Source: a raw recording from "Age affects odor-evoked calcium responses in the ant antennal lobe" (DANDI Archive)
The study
The authors image odour-evoked calcium in the antennal lobe of living clonal raider ants (Ooceraea biroi), about two weeks old (nurse-like) or two months old (forager-like), to ask whether odour coding differs with age. Stimuli are five general odorants, two alarm pheromones, or the paraffin oil solvent.

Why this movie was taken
It is one recording of many, a solvent control from a 15-day-old worker imaged on a day when odours were used at 3%. GCaMP6s in Orco-positive olfactory sensory neurons reports calcium in their axons in the glomeruli. Right antennal lobe; up is lateral, right is anterior. Top row: mean of 4 planes 25-70 µm deep; bottom row: mean of 4 planes 85-130 µm deep. Left: fluorescence, with separate fixed contrast for each row. Right: dF/F against the first 3 volumes (dark grey no change, brighter a rise, black a fall). 40 volumes, 1.21 s apart, 0 to 47.18 s; paraffin oil triggered from 2.4 to 7.4 s. Pixels 0.385 µm. Only 8 of 33 planes are used, so glomeruli elsewhere are missed. Planes are aligned in x and y only; depth shifts and bleaching are uncorrected and can alter the change panels.

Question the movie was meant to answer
Does fluorescence in the glomeruli change when solvent alone is given, and if so, when and where?

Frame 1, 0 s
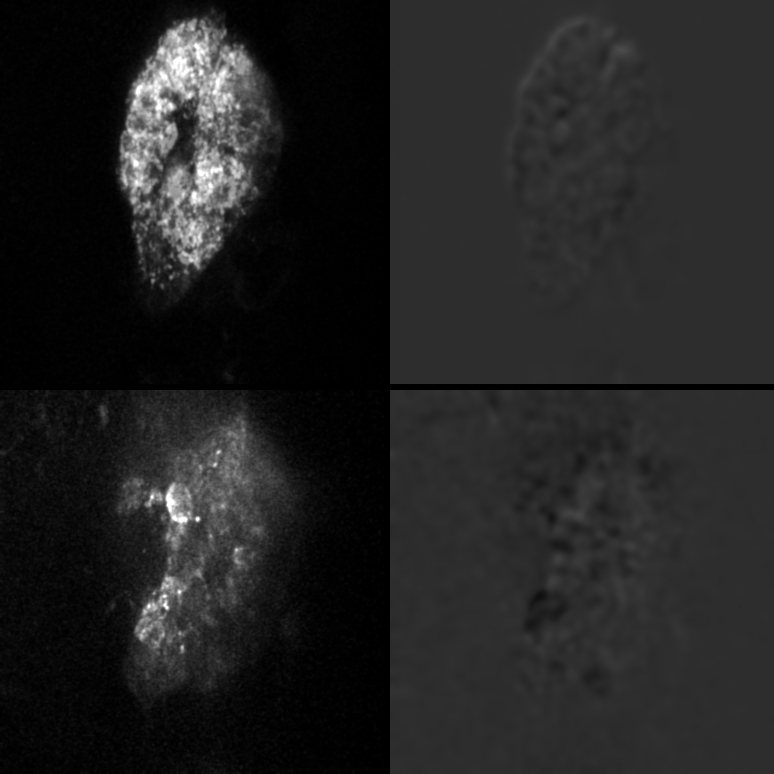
The right antennal lobe, the ant's first olfactory relay, is at rest before the solvent arrives. Olfactory sensory neurons in the antenna send their axons here. From other work, each typically pairs one tuned odorant receptor with the co-receptor Orco, and axons sharing a receptor converge on one glomerulus, of which this species has about 500. Odour opens the receptor channels, spikes travel to the terminals, and calcium enters and brightens GCaMP6s. Projection neurons and local interneurons are unlabelled, so only sensory input is reported.

In the shallow slab, labelled terminals pack tightly around a dark core, probably unlabelled neuropil or tracts. Deeper, the signal is sparser and hazier, with one bright compact glomerulus on the posterior side and a speckled cluster posterior and medial to it. This brightness reflects reporter amount and optical depth as well as resting calcium.

Change is near zero almost everywhere. The posteromedial cluster is slightly below its baseline, so it must brighten within the first three volumes, by a spontaneous calcium fluctuation or a small depth shift; the faint shallow rim suggests slight movement. Paraffin oil, triggered at 2.4 s, will test whether solvent, airflow or valve switching alone drives any of these axons.

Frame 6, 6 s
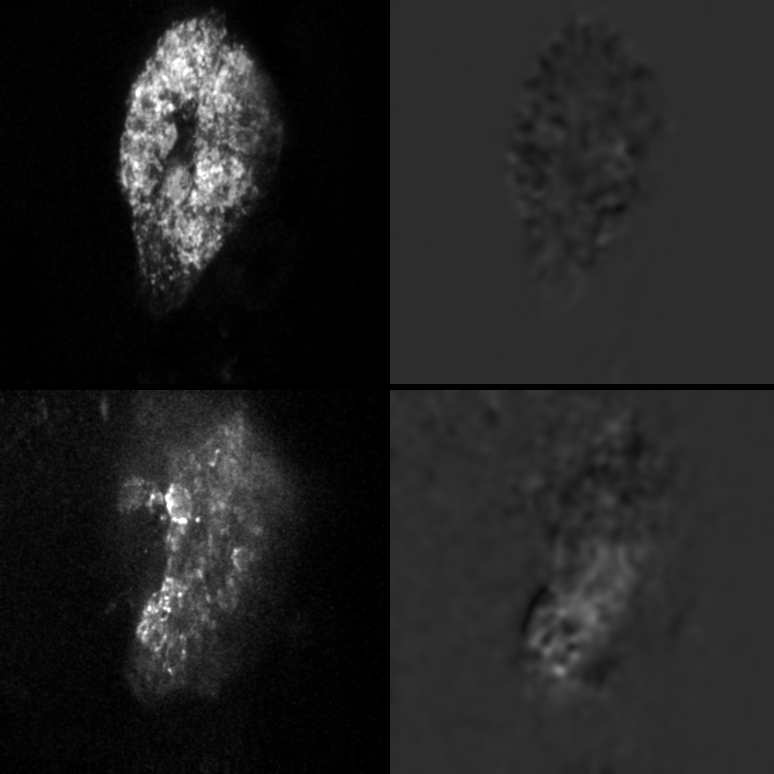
Solvent delivery is under way, and no glomerulus in the shallow slab responds clearly: its terminals show only fine mottling around or slightly below baseline, much as before the trigger. Deeper, the medial part of the posteromedial cluster rises a little from 4 to 5 s. At 6 s it climbs further and the neuropil just anterior to it brightens abruptly, from about 3% to 17% above baseline within one volume.

Calcium entry alone explains this poorly. A dark crescent opens along the cluster's posterior-lateral edge beside the rise, and the cluster's speckles have slid medially, and slightly anteriorly, by a little under a micrometre. The deep lobe as a whole is stretched by about 2% along its mediolateral axis, as a tilt, a depth shift or a slight deformation would do, while the shallow lobe has barely moved. Muscle or haemolymph movement could be responsible, perhaps prompted by the airflow. The broader anterior patch is less obviously edge-paired, so some real axonal calcium, evoked or spontaneous, remains possible. The bright compact glomerulus falls slightly below baseline, arguing against a lobe-wide response. The cluster's early flicker, already present before the trigger, now looks more like movement too.

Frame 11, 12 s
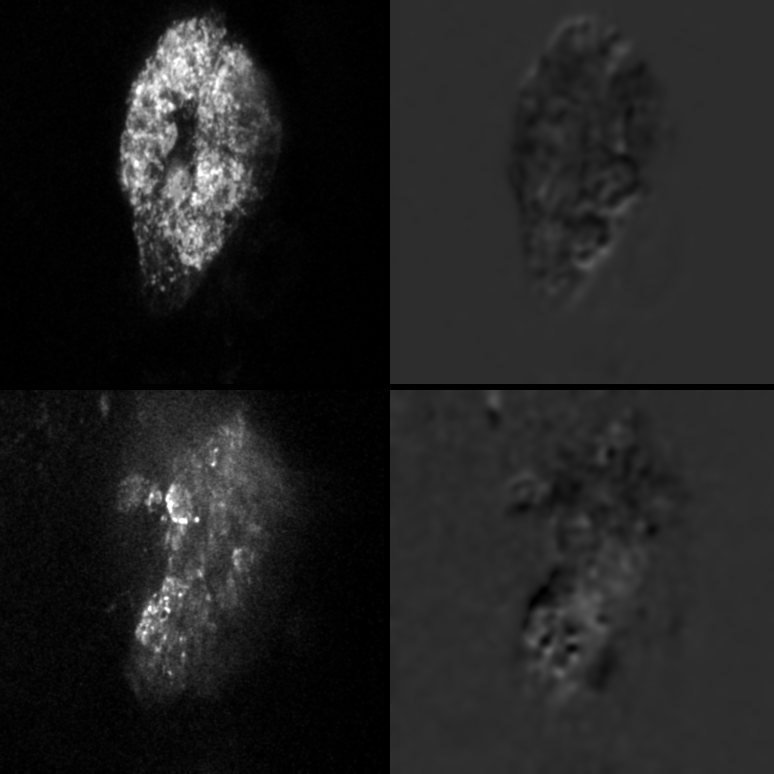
After the solvent ends at 7.4 s, the shallow terminals still show no discrete glomerular response. From 7 s, thin bright rims appear along the lobe's lateral and anteromedial margins, with light-dark relief around medial glomeruli and an interior slightly below baseline. The lateral terminals have moved laterally and the medial ones medially, a stretch of 1 to 2%. Calcium entering one receptor's axons should fill a whole glomerulus, so a change in how the lobe lies in the slab explains this better, perhaps with some bleaching.

In the deep slab, the patch anterior to the posteromedial cluster is highest at 8 to 10 s, about 19% above baseline, then falls to about 10% by 12 s. The medial part of the cluster fades with it, so the change is not confined to one glomerulus, while the dark crescent and displaced speckles remain. Because the deep lobe stays stretched as the patch halves, the fade could be a weak calcium rise clearing, but depth drift remains possible because neighbouring tissue is moving. The lateral deep neuropil dips by about 5%, and the compact glomerulus by about 11%, again arguing against general activation of Orco-positive axons.

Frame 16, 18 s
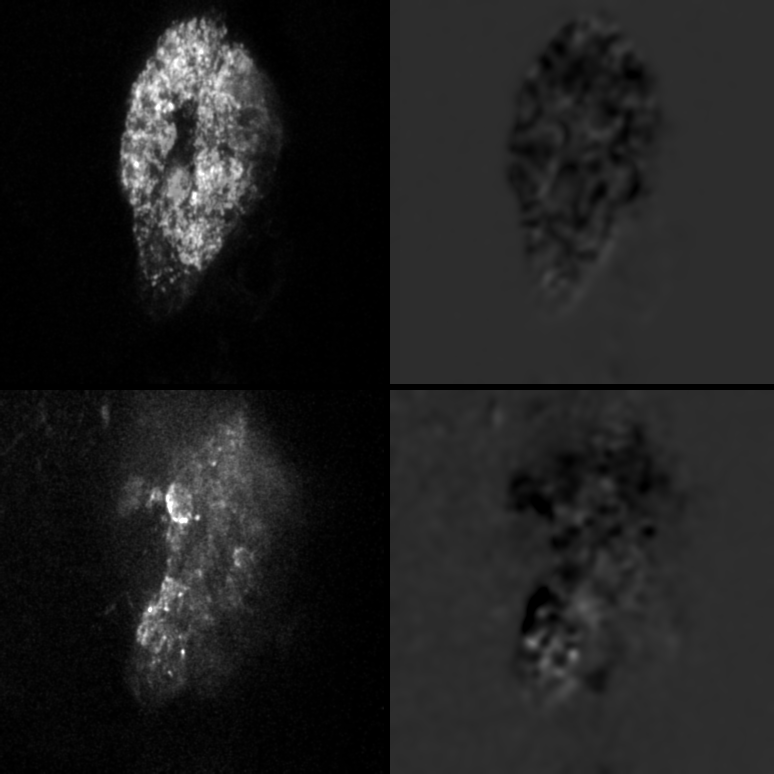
The deep lobe now looks more like tissue rocking in and out of its baseline position than axons clearing calcium. The patch anterior to the posteromedial cluster is still about 10% above baseline at 13 s, shrinks to small remnants at 15 s, is returning by 16 s and reaches 16% at 17 s, long after the solvent ended. The cluster's dark crescent and speckle relief weaken and return with it. At 15 s the cluster lies almost back at its starting position, the shallow rims vanish, and the mediolateral stretch of both slabs nearly disappears. Calcium clearing from terminals would not restore the original pattern at the same moment, so movement explains this dip and return better.

At 18 s the patch collapses again to near baseline while the crescent stays strong. The lateral deep neuropil, the dim terminals posterior to the compact glomerulus and the band's far end all dim in the same volume, so this looks like a shift of the whole deep slab more than one group of axons falling silent, although a small spontaneous calcium component remains possible. The shallow terminals darken in mottles, with no glomerulus rising as a unit.

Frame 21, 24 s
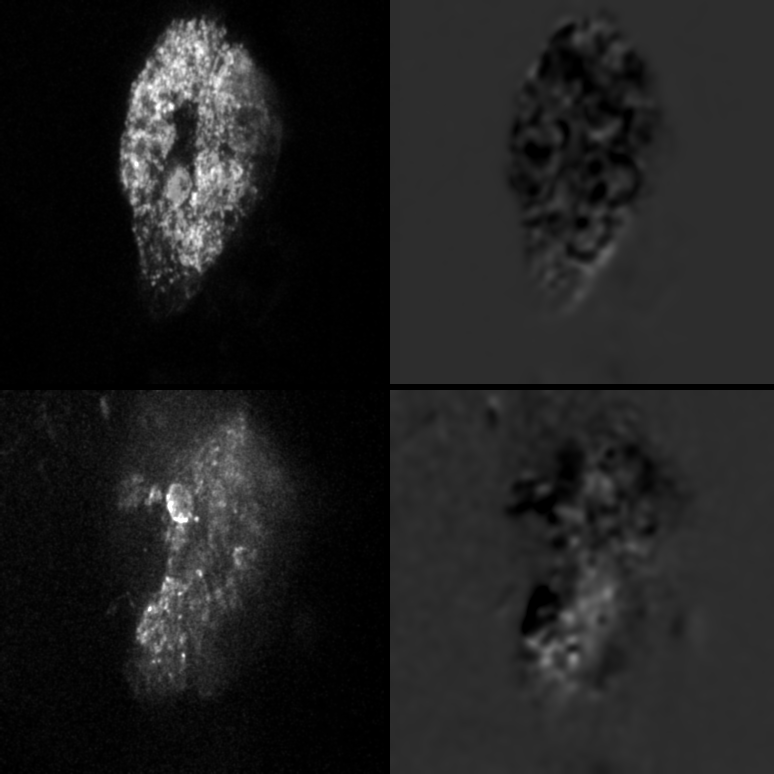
The antennal lobe keeps drifting from its baseline position, and no clear solvent response emerges. In the deep slab, the rise anterior to the posteromedial cluster rebuilds from 19 s. By 22 to 23 s it again reaches the region of a small ring-like glomerulus, ground it already covered during and just after delivery and more strongly then, so this is a recurrence and not a wave spreading into new axons. At 24 s its far end dims while the part beside the cluster climbs to about 19%, as high as after the solvent. Delivery ended at 7.4 s, so axons still driven by solvent would more likely be clearing calcium by now. The cluster's dark crescent grows to nearly twice its size at 19 s and the deep lobe is stretched mediolaterally by 3 to 4%, so displacement is probably bringing other terminals into the slab. A weak spontaneous calcium rise cannot be excluded.

The shallow lobe supports movement: its anteromedial rim brightens, dark arcs outline glomeruli, and an oval glomerulus beside the unlabelled core becomes more distinct while staying slightly below baseline. The general shallow darkening deepens somewhat, which bleaching could add to.

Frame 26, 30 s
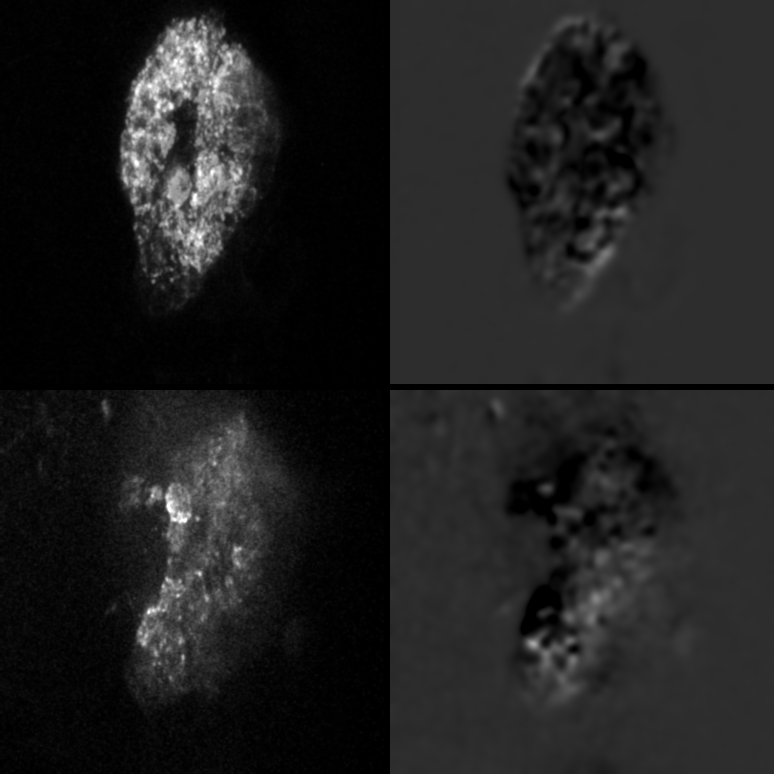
The lobe keeps moving slowly through the imaged depths, more than 20 s after solvent ended, and still no glomerulus lights up as a unit. In the deep slab the raised band anterior to the posteromedial cluster regains its anterolateral end from 25 s and peaks at 28 s. Beside the cluster it is then about 21% above baseline, slightly more than the 19% reached just after delivery. It dims at 29 s and recovers by 30 s. An unstimulated rise this large shows that the early one need not have come from solvent. The small ring-like glomerulus at the band's far end brightens and dims with the band, and the cluster's dark crescent keeps growing as its lateral speckles fade. Different terminals entering the slab would do this, although weak spontaneous calcium could still contribute to the smooth part of the band.

Around the compact glomerulus, the lateral neuropil stays dark and its posterior part darkens further, and the glomerulus's bright rim becomes patchier, as a changed section through it would look. In the shallow slab, the posterolateral and anteromedial margins are both bright by 30 s while the interior stays dark. A simple sideways slide would brighten one edge and darken the other, whereas here the lateral and medial parts have moved apart, stretching the shallow lobe by about 2.5% and the deep lobe by more than 4%. A depth shift, tilt or slight deformation fits better, with bleaching possibly adding to the interior loss.

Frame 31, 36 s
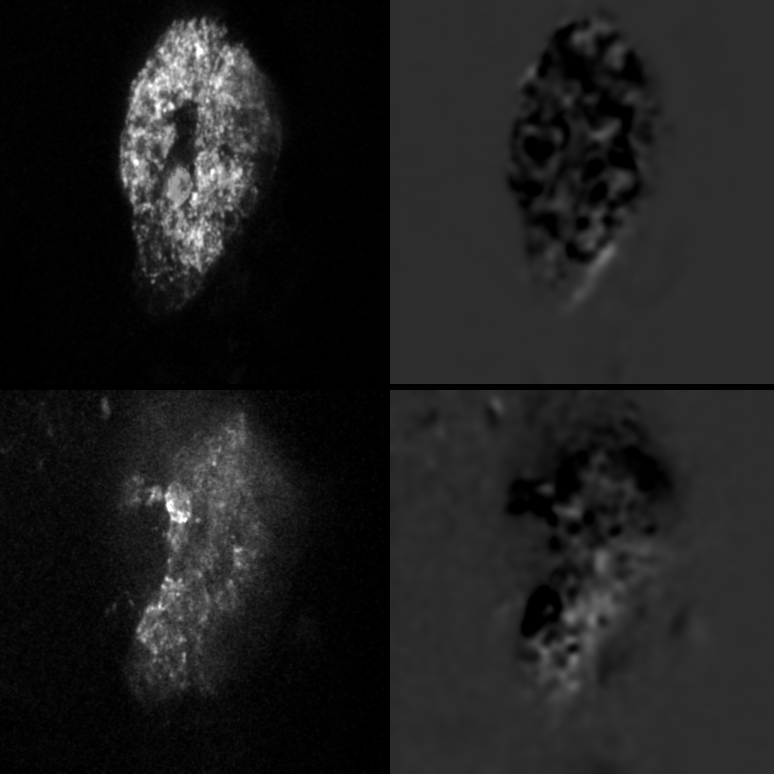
The lobe stays displaced from its starting depth, and nearly 30 s after solvent ended no glomerulus lights up as a unit. In the deep slab, the raised band anterior to the posteromedial cluster dims around 33 to 34 s and partly recovers by 36 s, but its anterolateral end is weaker and most of the rise now lies beside the cluster. This wavering has no fixed relation to the solvent pulse, and the medial part of the cluster rises and falls with it, so it does not look like one receptor's axons firing. The cluster's dark crescent has filled out to an oval, and its lateral bright speckles have softened, as expected if different terminals now occupy the slab. Weak spontaneous calcium in the band cannot be excluded.

In the shallow slab, the posterolateral rim largely fades while the anteromedial rim weakens but persists. This need not mean a sideways slide: the slab is still stretched mediolaterally by nearly 2% with no net sideways displacement, so depth shift, tilt or deformation remains the better reading, and general dimming would erase the fainter rim first. The interior darkens further, perhaps partly from bleaching. The oval glomerulus beside the core stands out more because terminals around it dim; it shows no clear rise above baseline itself.

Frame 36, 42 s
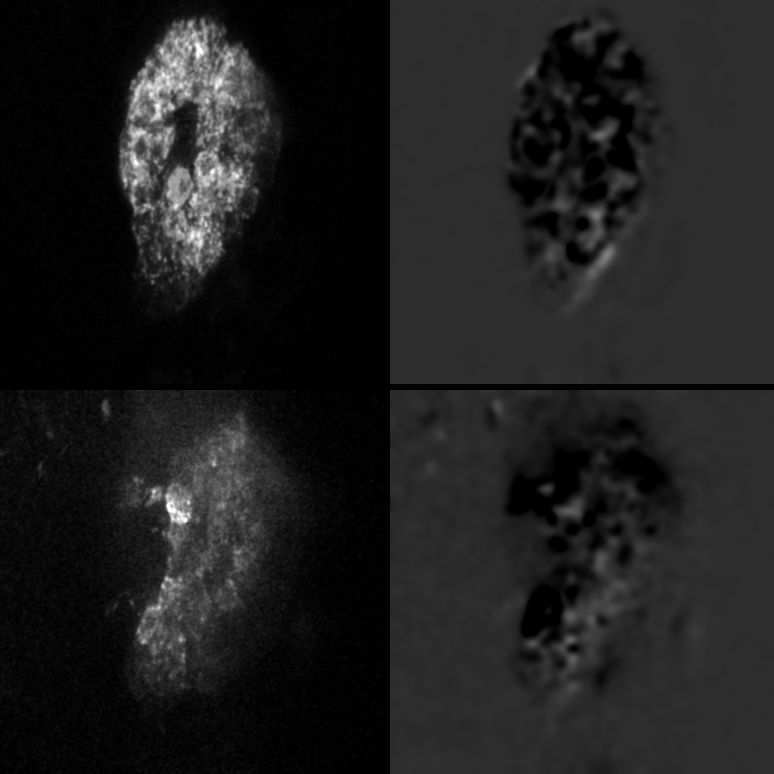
The antennal lobe is still drifting slowly, and 35 s after solvent ended no glomerulus lights up as a unit. Each volume closely resembles the one before, but the pattern of terminals moves steadily further from where it began. In the shallow slab the terminals keep the mottled loss and a weaker anteromedial rim, and the oval glomerulus beside the core stays flat, slightly below baseline. The loss is patchy where bleaching alone should dim terminals more evenly, so misaligned terminals probably explain much of it.

In the deep slab the band anterior to the posteromedial cluster dims at 38 to 39 s, recovers only to about 10% by 40 to 41 s and weakens again at 42 s. The medial part of the cluster follows it, while the dark oval changes little until it enlarges at 42 s as the band falls. The small ring-like glomerulus near the band's anterolateral end becomes harder to pick out by 42 s, as expected if its terminals are partly leaving the slab. Small back-and-forth depth movements fit this wavering best, but movement and brightness are not tightly coupled, so weak spontaneous calcium in the band remains possible. Neither follows the solvent pulse.

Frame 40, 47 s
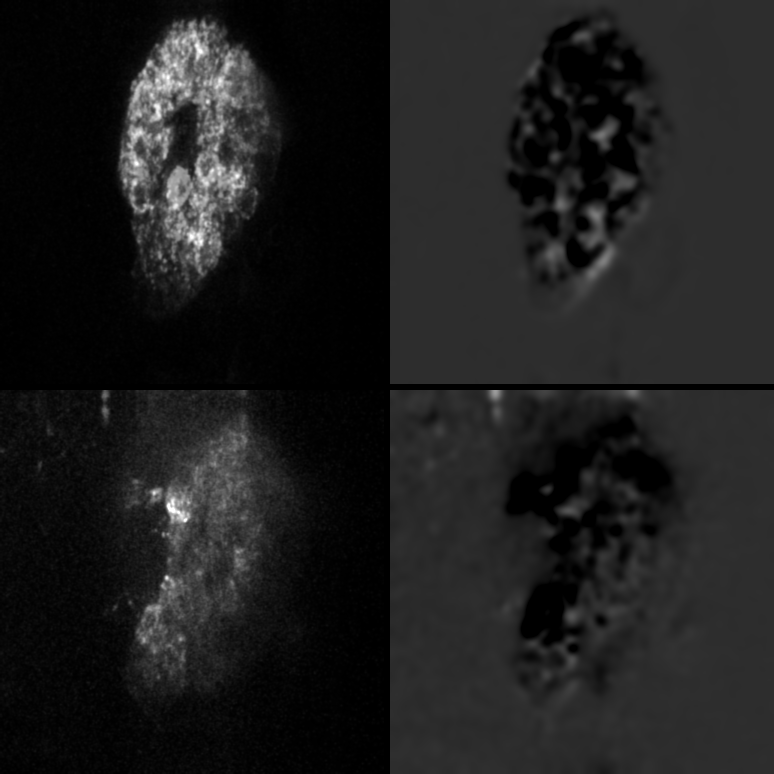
The lobe is still moving as the recording ends. In the deep slab, the band anterior to the posteromedial cluster brightens again to about 14% at 44 to 45 s, halves by 46 s and is slightly below baseline by 47 s. That time course would suit a weak GCaMP6s transient. However, the cluster's dark oval shrinks as the band brightens at 44 s, and the medial part of the cluster rises and falls alongside, as a depth movement would produce. The oval is large again at 45 s while the band is still raised, so spontaneous calcium remains possible. By 47 s the oval widens, neighbouring neuropil darkens and the compact glomerulus loses part of its lateral side, as expected if the slab now cuts different terminals.

In the shallow slab, a ring-like glomerulus at the anteromedial margin becomes clearer and the anteromedial rim changes shape, again favouring movement. Both slabs have lost about a fifth of their starting fluorescence, mostly gradually, so bleaching probably adds to the displacement.

Across the recording, no glomerulus shows a response clearly locked to paraffin oil. The early deep rise during delivery recurred without stimulation, at 28 s slightly larger than just after delivery, so it is weak evidence for solvent-driven input. Small responses hidden by movement, or in unsampled planes, cannot be excluded.

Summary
Olfactory sensory neurons carry receptor activity from the antenna into glomeruli of the antennal lobe, where calcium entering their terminals brightens GCaMP6s. Projection neurons and local interneurons are unlabelled.

At 0 s the terminals were near baseline, apart from small early fluctuations. During paraffin oil (2.4 to 7.4 s), the shallow glomeruli stayed flat or slightly low. In the deep slab, neuropil anterior to the posteromedial cluster brightened abruptly at 6 s and was highest, about 19%, at 8 to 10 s. At the same time the cluster slid medially and a dark crescent opened on its posterior-lateral edge. At 15 s the lobe came almost back to its starting position and the band nearly vanished. Both then returned; the band wavered, peaked at about 21% at 28 s, rose again to 14% at 44 to 45 s, and was gone by 47 s.

Meanwhile both slabs lost about a fifth of their fluorescence, the crescent filled to an oval, and the section through the lobe stretched mediolaterally, by about 2% in the shallow slab and 3 to 5% in the deep one. A depth shift, tilt or slight deformation would do this, with bleaching adding to the loss. Much of the change therefore probably reflects which terminals lay in the slab; weak spontaneous calcium remains possible in the band.

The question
Fluorescence changes, but no glomerulus shows a clear solvent-locked response, so the movie answers the question partly. The shallow lobe has no discrete rise during delivery or at 12 s. The deep band rises at 6 s, within the pulse, but it reaches the same height at 24 s, slightly more at 28 s, and rises again at 44 to 45 s, long after solvent ended. The medial part of the cluster wavers in step with it, so it is not one glomerulus acting alone. That recurrence, beside displaced anatomy, makes the early rise weak evidence for a response. In solvent recordings from two other young ants, brief regional rises of about 15 to 17% also occur, one in the deep slab at 4 s and one in the shallow slab at 8 s, but neither repeats this band. Broad losses build up from 12 to 47 s, as drift and bleaching would produce. A strong, lobe-wide response in the sampled planes is unlikely; a small one hidden by movement, or in the 25 unused planes, is not excluded. Two propionic acid recordings from this same ant also show dimming and shifting, without a clean glomerular rise to serve as a positive control.

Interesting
1. Glomeruli differ in how label fills them. The oval one beside the core looks fairly evenly filled (24 to 47 s), while one just anterior to it (clear from 36 s), one at the anteromedial margin (47 s) and a deep one (an incomplete ring from 0 s) look ring-like. Sensory axons are reported to favour the glomerular rim in honeybees, so innervation may differ here too. Moderately sure of the appearance, unsure of the cause, since section level matters. Test: high-resolution stacks of fixed lobes with a synaptic counterstain.

2. The deep band wavers repeatedly without further stimulation. It could be spontaneous sensory firing: olfactory sensory neurons of clonal raider ant pupae show spontaneous calcium transients [PMC13733831], but adults may differ. Movement is more likely, since the band rises and falls with neighbouring tissue; low confidence in calcium. Test: three-dimensional registration with a calcium-insensitive co-label, with and without antennal nerve section.

3. The lobe's displacement begins during delivery, in the deep slab at 5 to 6 s and in the shallow slab at 7 s, and then wavers. Airflow might provoke muscle or haemolymph movement, but one trial cannot separate this from coincidental drift. Low confidence. Test: repeated air, solvent and no-valve trials while filming the antennae and mouthparts.

